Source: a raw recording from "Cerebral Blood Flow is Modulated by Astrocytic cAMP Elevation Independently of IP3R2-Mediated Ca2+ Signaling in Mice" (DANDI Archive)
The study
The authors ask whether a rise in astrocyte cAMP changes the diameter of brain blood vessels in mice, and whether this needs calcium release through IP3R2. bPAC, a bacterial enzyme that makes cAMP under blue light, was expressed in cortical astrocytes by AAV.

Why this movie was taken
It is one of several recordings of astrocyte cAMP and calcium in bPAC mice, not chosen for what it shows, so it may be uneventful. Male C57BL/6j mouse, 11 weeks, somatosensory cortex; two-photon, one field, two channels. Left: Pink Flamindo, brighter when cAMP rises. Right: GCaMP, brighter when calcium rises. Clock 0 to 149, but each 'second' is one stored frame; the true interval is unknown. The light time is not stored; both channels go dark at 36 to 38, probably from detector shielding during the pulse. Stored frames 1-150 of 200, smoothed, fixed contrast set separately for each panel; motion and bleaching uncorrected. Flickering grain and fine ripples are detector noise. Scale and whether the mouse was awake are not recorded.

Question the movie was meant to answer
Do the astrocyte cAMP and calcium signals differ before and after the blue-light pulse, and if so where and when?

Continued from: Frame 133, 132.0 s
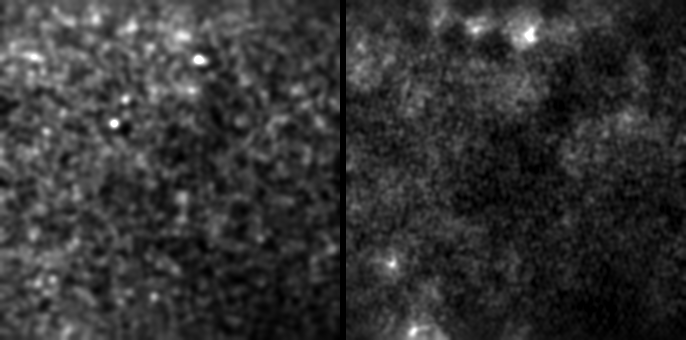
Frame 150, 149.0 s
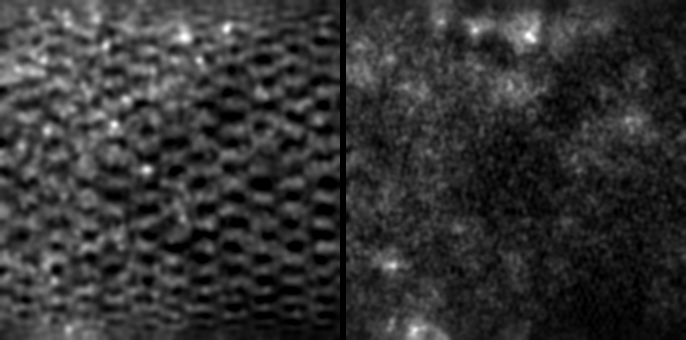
The astrocytes reach the end of this excerpt with calcium and cAMP signals back at baseline and no new event. In Pink Flamindo, the lower of the two points left of the steady one brightens at frame 135; both are visible at frames 140, 143 and 146 but not at 141, and both are weak at frame 149. The spot just above the steady point is present at frames 135, 140 and 141. These are probably granules moving through focus. The lattice strengthens from frame 143, so the new spots at frame 149 are unproven.

GCaMP stays brightest at the upper-edge and lower-left sites. A small patch right of the dark band looks brighter at frame 149, but it only matches its own baseline level, so it is not a calcium event.

Across the presumed pulse, calcium changed clearly: GCaMP was about doubled over most of the field at frames 38 and 39 and near baseline by frame 43. A much smaller Pink Flamindo gain, beyond leaked GCaMP light, lasted until about frame 55. This supports a strong, brief calcium response and suggests a weak cAMP rise, but it does not show that cAMP caused the calcium rise; arousal or a direct light effect could contribute.

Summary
Cortical astrocytes normally raise cAMP through Gs-coupled receptors and release calcium from the ER, largely through IP3R2. bPAC bypasses the receptors, making cAMP under blue light. Before the pulse, calcium was mostly steady, but one left-border compartment rose by about half at frame 19 and recovered by frame 22. GCaMP also crept up about 10% at frames 33 to 35. Both channels went dark at frames 36 and 37, presumably during the pulse.

At frames 38 and 39 GCaMP was about 2.3 times baseline across nearly the whole field, then fell to near baseline by frame 43, as SERCA and export would do. Pink Flamindo rose about 30%, but most of this follows the GCaMP map at about one seventh of its size and is probably leaked GCaMP light. A smaller remainder, about 5 to 8% in the brighter tissue, lasted to about frame 55. Later, only the left-border compartment was clearly active, weakly, at frames 77 to 80 and 119 to 123.

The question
Yes for calcium, and possibly for cAMP. Calcium is transiently raised along the upper edge, left border, lower left and right of the dark band; the band gains much less, so this is not an even offset. Steady Pink Flamindo points keep their brightness, so a depth shift cannot explain it, though the tissue shifted slightly. Onset is hidden at frames 36 and 37. Four other bPAC recordings also show a calcium surge after the dark interval, one of them starting only several frames after detection returned, so it is not simply a detector after-effect. A small Pink Flamindo gain appears in three of those four, weakly in one. Fold changes are above the display floor, not true fractional changes. Without a two-photon light-only control, neither change can be assigned to bPAC.

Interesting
1. Calcium peaks first and large, while the possible cAMP signal is small and slower. In other work cAMP makes IP3 receptors more responsive but does not open them alone (PMC5471599), so ongoing IP3 production may be needed. Alternatively, the flash startles the mouse: air puffs raise astrocyte calcium without detectable Pink Flamindo change (PMC6981284). Confidence in the calcium rise is high; in its cause, low. Test bPAC-negative mice, IP3R2 knockouts and adrenergic blockers.

2. The Pink Flamindo remainder may be cAMP or sensor photoswitching. In HeLa cells blue light alone changed it little (PMC5544736), which favours cAMP. Confidence is moderate to low. Test a cAMP-insensitive sensor and a GCaMP-only mouse to measure leakage.

3. Sites recover at different times: the left border is near baseline by frame 40, the compact site right of the dark band stays high at frame 40, and the one inward of the lower-left sites lasts to about frame 41. Confidence in the order is fairly high; in endfoot identity, low. Label vessels with dextran.

4. Pink Flamindo points vanish together at frame 125, as the tissue shifts, and mostly return at 126. They are probably granules, such as lysosomal sensor or lipofuscin. Confidence is moderate. Test with lysosome labelling.

